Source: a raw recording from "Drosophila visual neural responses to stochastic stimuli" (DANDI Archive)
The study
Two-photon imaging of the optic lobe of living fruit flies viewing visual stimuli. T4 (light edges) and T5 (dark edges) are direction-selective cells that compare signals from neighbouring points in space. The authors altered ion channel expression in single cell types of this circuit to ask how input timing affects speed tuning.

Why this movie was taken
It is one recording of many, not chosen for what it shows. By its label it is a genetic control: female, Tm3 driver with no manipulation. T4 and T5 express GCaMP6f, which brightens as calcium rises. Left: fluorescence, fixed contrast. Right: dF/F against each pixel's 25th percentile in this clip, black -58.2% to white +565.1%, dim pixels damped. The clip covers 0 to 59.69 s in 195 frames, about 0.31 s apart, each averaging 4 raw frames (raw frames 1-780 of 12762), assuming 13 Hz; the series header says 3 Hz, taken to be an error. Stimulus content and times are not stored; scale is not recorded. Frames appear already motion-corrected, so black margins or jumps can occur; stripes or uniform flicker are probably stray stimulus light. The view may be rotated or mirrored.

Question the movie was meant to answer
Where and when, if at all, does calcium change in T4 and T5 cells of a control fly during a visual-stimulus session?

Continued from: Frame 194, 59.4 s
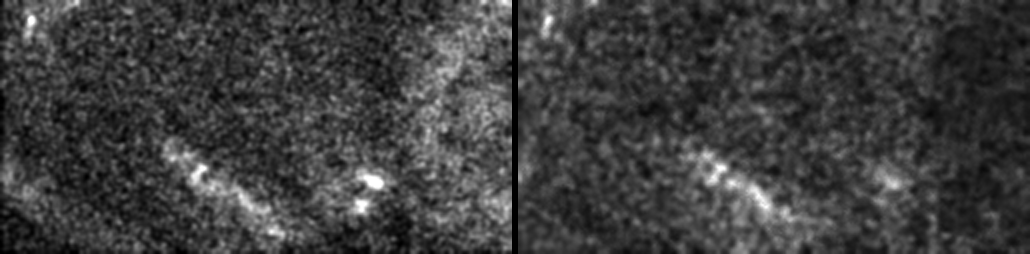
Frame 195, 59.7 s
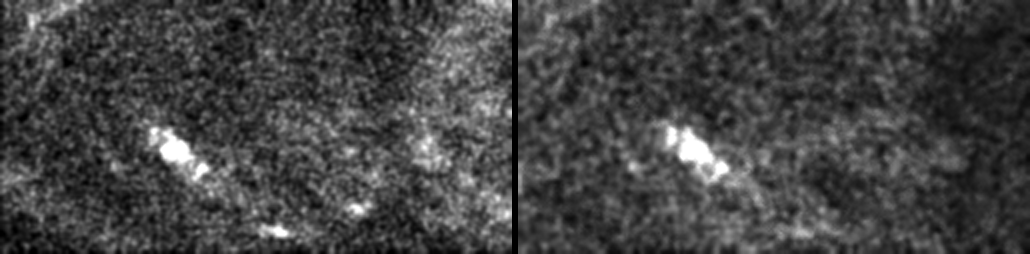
The fifth wave strengthens as calcium in the T4/T5 processes concentrates at the strip's leading end. Within 0.3 s the groups furthest from the dense mass brighten sharply, while the half nearer the mass falls to a faint tail. This repeats the first wave almost exactly 48 s later, and strengthens the case for the same edge driving the same columns in order. The cluster beside the dense mass also loses its dF/F, and a site on the mass's border lights up, as at 11.7 s. A bright spot at the strip's starting end, absent at rest, is probably lingering activity there.

The clip ends mid-wave. In this control fly, calcium rises as brief waves through the dim tissue, along opposite directions, and also in the dense mass during brightening, separated by quiet whenever the screen light is steady. This is what direction-selective cells should produce. The stray light suggests which waves belong to light edges and which to dark, but without stored stimulus times T4 versus T5 stays an inference, and layer and preferred direction remain unresolved.

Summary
T4 and T5 compare neighbouring visual inputs arriving with different delays, so a moving edge drives them strongly in their preferred direction; GCaMP6f reports the resulting calcium. These cells were mostly near resting calcium, interrupted by brief responses. Curved bands and the corner band rose at 7.7, 31.7 and, more weakly in the curved bands, 55.7 s. A wave travelled along an oblique strip, away from the dense mass, from 10.8 to 12.9 s. It recurred at about 22.8 to 24.9 s, with a parallel track beside it to 25.2 s, and began again at 58.8 s, unfinished at the clip's end. Two waves ran roughly opposite, from about 33.5 to 35.7 s and from 45.5 to 47.7 s. The dense mass responded too, at 12.6 to 14 s and 33 to 35 s. Stray screen light rose and fell smoothly about every 24 s, and nearly all responses fell on its slopes. Probably, light and dark edges moving in opposite directions drove neighbouring columns in turn.

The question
The movie largely answers this. Calcium rose in local groups of processes in the dim tissue, for about two seconds per wave, and in the dense mass during brightening. The clearest evidence is the ordered advance at 10.8 to 12.3 s, its repeats at 22.8 to 24.3 s and 58.8 to 59.7 s, and the opposite advances at 33.8 to 35.1 s and 45.5 to 47.4 s. Frames at 0.0 and 15.4 s show no strong local response, under a dark and a bright screen respectively. Two other control recordings show the same light schedule and the same order of wave directions, so the timing comes from the stimulus. The movie cannot prove T4 versus T5 or identify layers, and control recordings alone say nothing about Tm3's effect on speed tuning.

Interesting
First, waves came in pairs about 12 s apart sharing a direction, one as the screen brightened and one as it dimmed. T4 prefers light edges and T5 dark ones [PMC5582866], so each pair may show T4, then T5, of one preferred direction. I am fairly confident of the pairing, less of the cell types; aligned stimulus times or T4-only labelling would test it.

Second, the dense mass followed the two complete waves of brightening, in opposite directions, but showed no detectable response to either wave of dimming. T4 dendrites in medulla layer 10 would behave so. Its high baseline hides this in dF/F, although one patch nearly doubled. I am moderately confident; a dendritic marker would identify the compartment.

Third, the curved bands and corner band rose at the start of each brightening, whichever direction the wave then took. They could view the place where the edge appears, or respond to its onset. I am unsure; whole-field flashes compared with edges starting elsewhere would separate these.

